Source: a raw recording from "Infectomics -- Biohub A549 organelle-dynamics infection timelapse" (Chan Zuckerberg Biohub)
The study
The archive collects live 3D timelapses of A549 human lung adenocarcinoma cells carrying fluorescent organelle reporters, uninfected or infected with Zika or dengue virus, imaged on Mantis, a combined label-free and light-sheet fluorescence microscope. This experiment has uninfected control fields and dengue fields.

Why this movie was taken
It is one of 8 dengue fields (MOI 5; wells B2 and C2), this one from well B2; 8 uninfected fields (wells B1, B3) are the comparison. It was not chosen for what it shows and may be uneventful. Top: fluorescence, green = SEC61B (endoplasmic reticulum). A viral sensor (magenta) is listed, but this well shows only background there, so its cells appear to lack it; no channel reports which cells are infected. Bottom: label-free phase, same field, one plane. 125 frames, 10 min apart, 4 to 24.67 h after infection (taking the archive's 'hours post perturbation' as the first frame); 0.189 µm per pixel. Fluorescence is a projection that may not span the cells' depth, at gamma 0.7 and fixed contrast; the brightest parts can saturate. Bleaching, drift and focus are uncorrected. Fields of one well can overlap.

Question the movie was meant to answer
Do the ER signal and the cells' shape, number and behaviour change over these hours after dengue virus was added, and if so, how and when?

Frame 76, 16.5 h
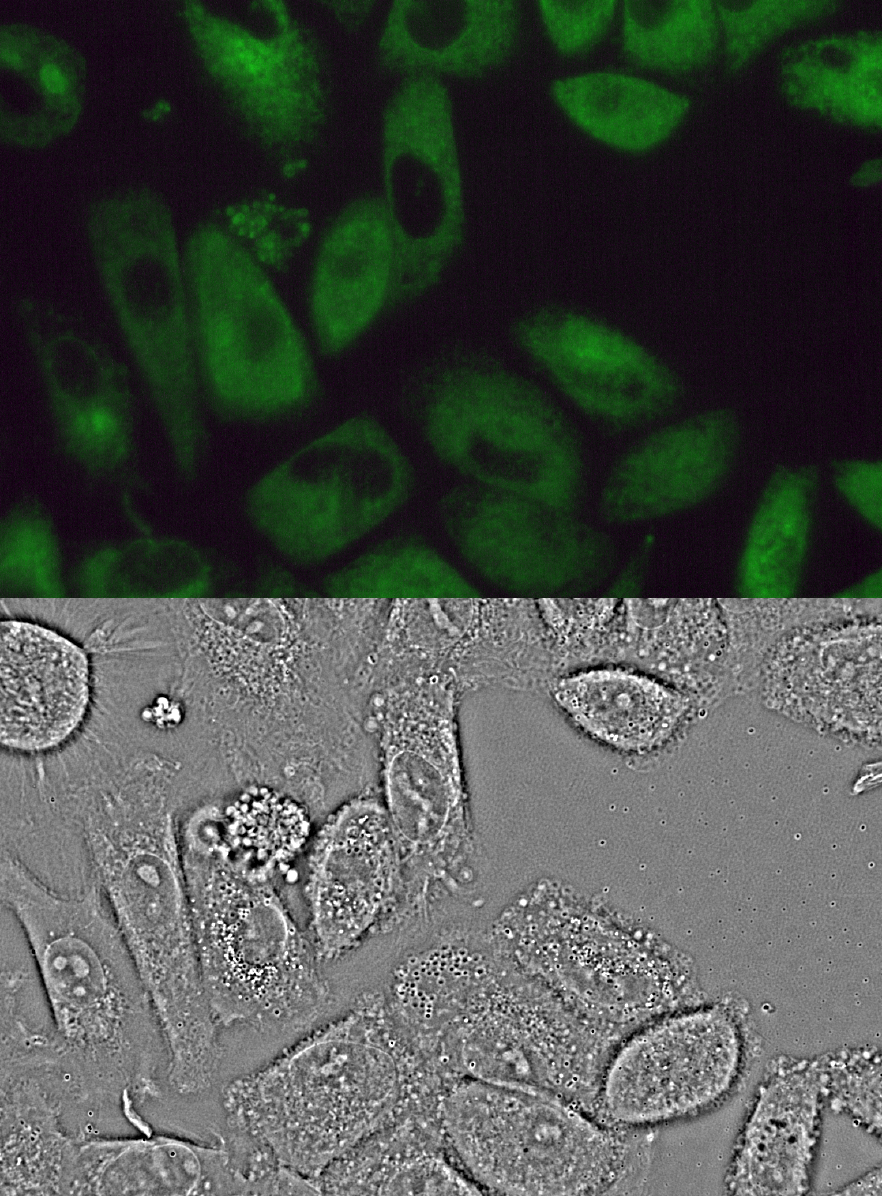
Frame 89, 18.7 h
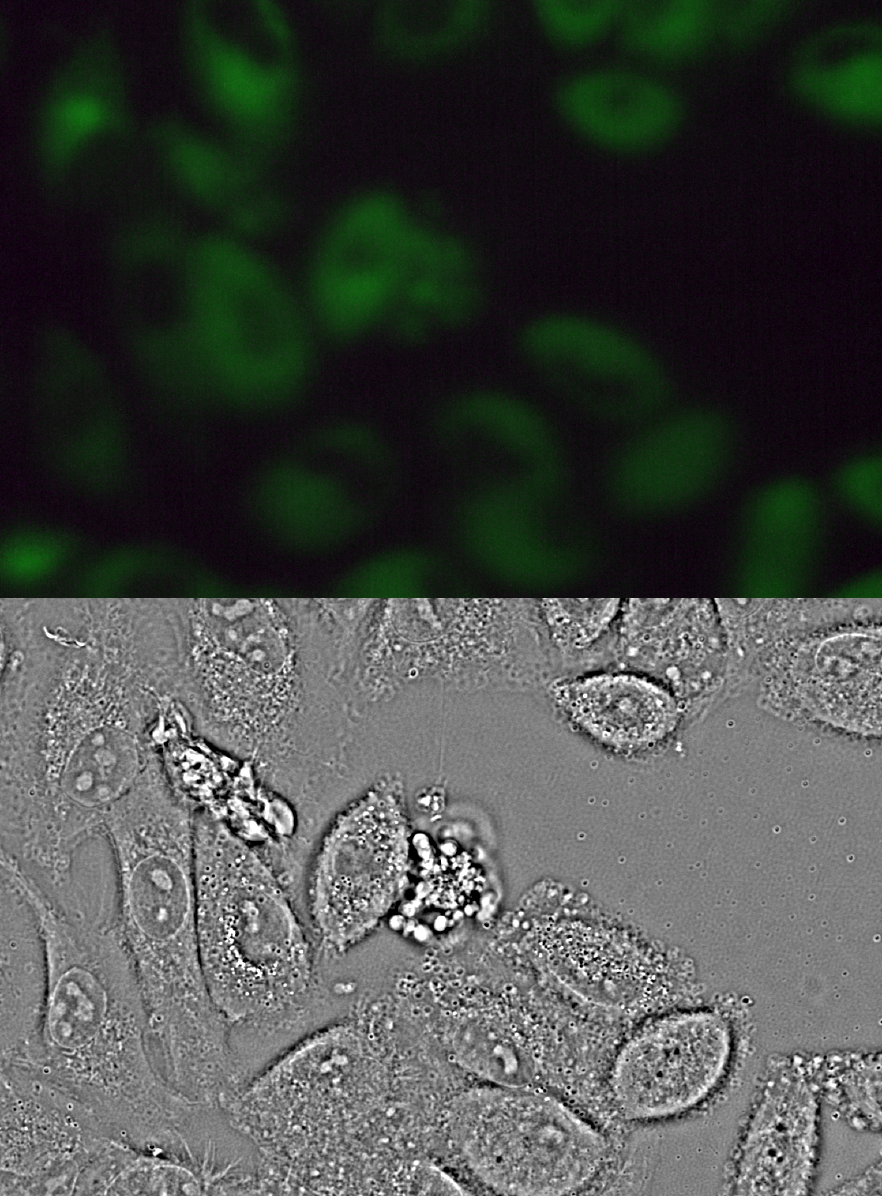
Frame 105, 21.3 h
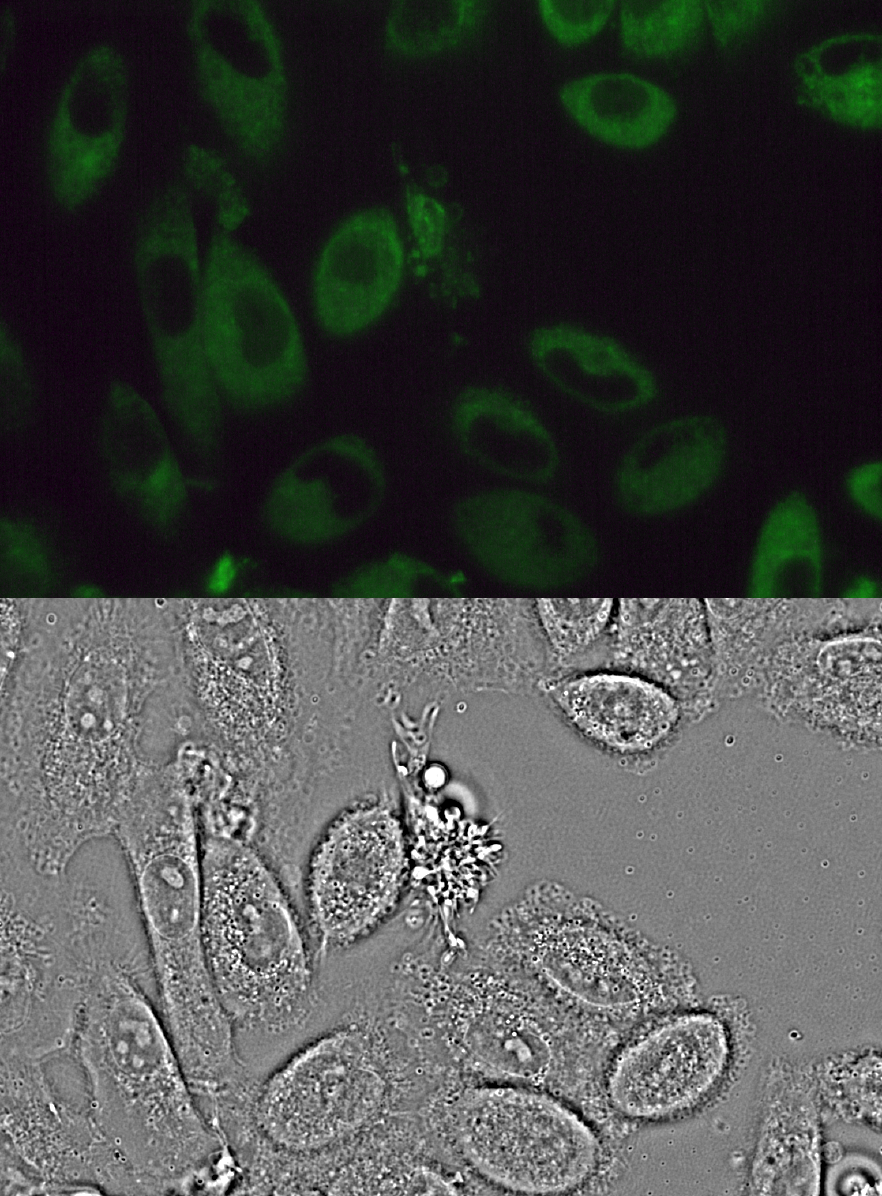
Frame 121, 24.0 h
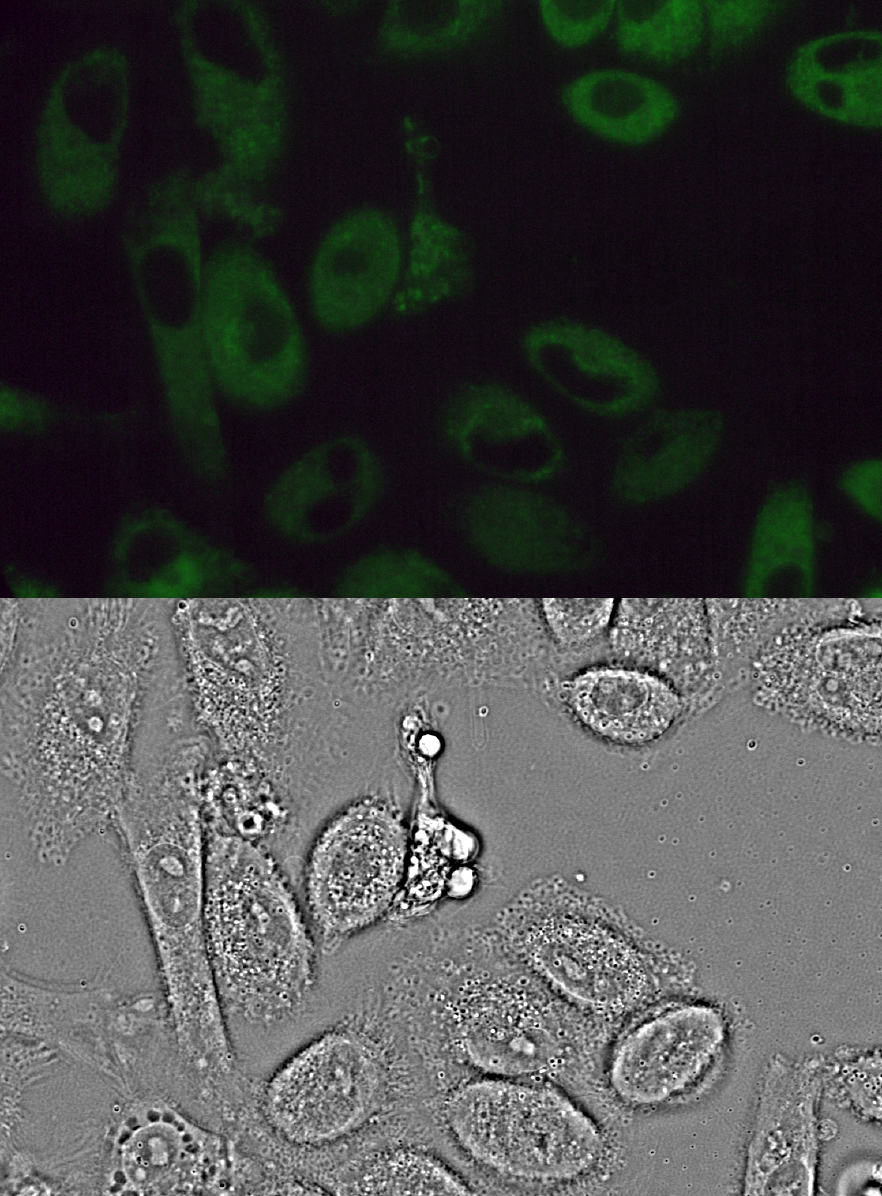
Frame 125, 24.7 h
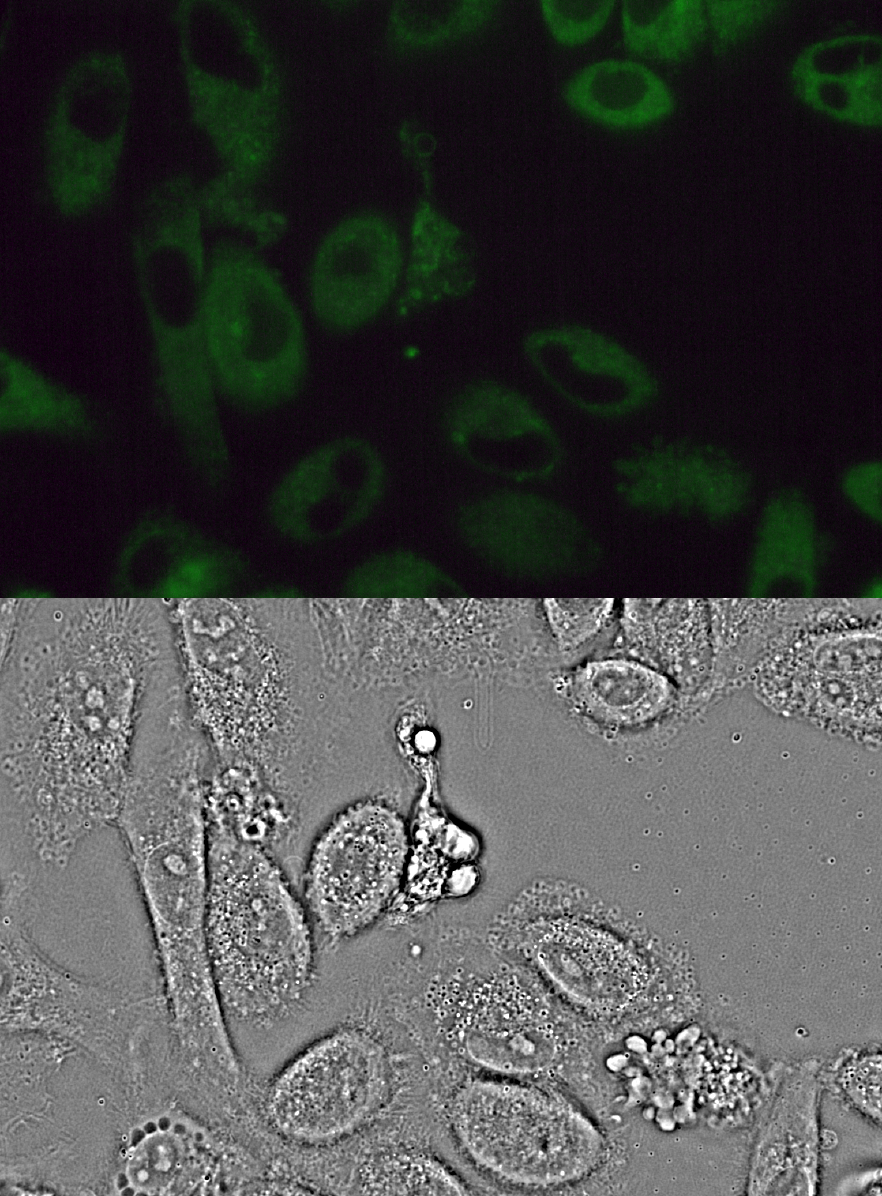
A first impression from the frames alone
A corpse puts out beaded, SEC61B-carrying strands that reach a live neighbour, which later shows bright SEC61B puncta. More than 2.5 h after it blebbed, the corpse becomes spiky and a row of SEC61B puncta runs from it to the edge of the lower neighbour (about 21.0-21.7 h). By 22.2 h and again at 24.0 h the neighbour carries discrete bright puncta along its margin that were not obvious earlier. Established: apoptotic cells can extend beaded apoptopodia that shed fragments, and epithelial neighbours can engulf fragments. Inference: ER-containing pieces may be handed to a survivor, which in an infected culture could also carry viral membranes. The strands could instead be old retraction fibres on which blebs have collected, and the puncta could be the neighbour's own ER or lie on its surface.

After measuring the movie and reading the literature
Dead cell's beaded strand retracts; transfer not shown
Hours after one cell in a dengue-treated culture died, its remains put out a beaded strand carrying an ER marker that overlay a living neighbour and mostly withdrew within about an hour; bright dots in that neighbour had begun to increase before then, so a hand-over of ER fragments is not shown.

What the hand-over claim most needs cannot be run: no z-stack, unlabelled recipient, endolysosomal marker or infection marker is available. The tests that could be run, timing and bead fate, speak mostly against it.

A cell bordering the gap dies at 17.8 h (frame 84), rounding and blebbing into ER-filled bubbles. About 2.7 h later its corpse turns spiky, and at 21.0 h (frame 103) one row of SEC61B beads runs from it over the thin lamella of the lower-left neighbour, N1. The strand is real. It is probably not an old retraction fibre, since nothing spans the gap at frames 92-99 and hairs appear at 100-101, though fibres outside the single phase plane are possible.

The visible beads then move back: about 10 um between frames 107 and 110. In this one strand, none was seen entering N1. Ten-minute steps and a projection could hide a small deposit, and beads above or below N1 would look as if in contact.

N1 does become punctate. Measured against five other cells in the same frames, which cancels most focus and bleaching change, its spot contrast is 1.03 at frames 60-91, 1.31 at 92-98 and 1.81 from 103 on. The rise thus starts before the beaded strand, and the puncta flank the nucleus. Three results go the other way: the best single step falls at frame 100, near the first hairs; contrast keeps rising after 103; and a loose faint SEC61B body lies near N1 at 100-101. Puncta counts alone are weak evidence, since N2 often shows some. Uptake of earlier loose debris therefore remains a serious rival.

Elsewhere, one of three cells followed in an uninfected movie rose from 0.27 to 0.70 beside a corpse, and one in another dengue field rose from about 0.25 to 0.6 with no strand seen reaching it. These cells were selected, but they show that neither dengue nor a strand is required. Spiky or beaded corpses recur in two of three other dengue fields and in an earlier corpse here. One control corpse laid a beaded row, then swelled and burst; controls have too few deaths for comparison.

The nearest paper opened, PMC12528690, already shows membrane strands and vesicles from influenza-infected apoptotic A549 cells spreading infection; PMC4490561 describes beaded apoptopodia in monocytes. The archive has no paper. What remains new is small: one late, SEC61B-carrying strand that withdraws. The cause of N1's puncta is untested.

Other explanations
1. N1 engulfed loose fragments from the initial blebbing (84-88) or the small body seen at 100-101, not the strand: ~20%. For: timing (rise from ~92, step at ~100), adjacency to the corpse, and the punctate control cell also beside a corpse. Against: no fragment followed into a cell; puncta on both flanks of the nucleus.
2. Strand delivers beads to N1, as proposed: ~8%. For: further rise after 103; distal beads overlie the lamella at 103-107; a small piece could be left between frames. Against: rise starts earlier; visible beads withdraw; no match of position.
3. Puncta only a focus, bleaching or projection effect: ~10%. Late frames are sharper and a projection can superpose surface debris; but 5 other cells in the same frames do not rise in step.
4. Dengue-induced ER structures in N1: ~2%; untestable, no infection marker, and similar puncta occur in an uninfected well.
Separate question, origin of the strand: old retraction fibre with blebs collected on it, ~15%. Ridges existed under the living cell at 76-83, but nothing spans the gap at 92-99 and fine hairs appear first at 100-101; fibres outside the one phase plane are possible.

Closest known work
Nearest, PMC12528690 (opened by passages): 'footprint of death'; retracting apoptotic adherent cells, including influenza-infected A549 at 19-24 h, leave membrane strands that round into large vesicles, flag the site to phagocytes, and can carry virus to healthy A549. Same: A549, virus-exposed culture, similar hours, strands with vesicles. Differs: influenza, substrate-bound remnants, no ER marker noted in the passages read. Left as new: only that one late strand carries SEC61B and withdraws.
PMC4490561 (opened by passages): beaded apoptopodia in apoptotic monocytes, beads sheared off; not found in the neuronal, squamous or cervical epithelial lines tested. Differs: cell type, and beads here pull back.
PMC7210108 (opened by passages): apoptotic bodies of influenza-infected monocytes infect A549; isolated bodies.
Abstracts only: PMC12817897 (beaded apoptopodia in influenza-infected macrophages); PMC11578469 (epithelial neighbours engulf apoptotic vesicles in zebrafish); PMC9640912 (live ER reporter in dengue infection). No paper found on dengue transfer by strands.

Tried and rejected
Automatic bead detection in the gap gave many low-contrast noise peaks at 5 SD; only beads above ~40 SD or visible in the panels were used, and its edge finder failed at 106-107. Automatic tracking merged N1 with S early, replaced by fixed regions. 'A punctum at all before frame 103' was rejected as the sole test, because N2 shows puncta in 19 of 31 frames at 60-101; the same-frame ratio to other cells is used instead. Ranking all cells by punctateness mostly picked corpses, debris and one mis-sized mask (main 126,449). Searches for microtubule spikes in apoptotic epithelium found nothing useful.

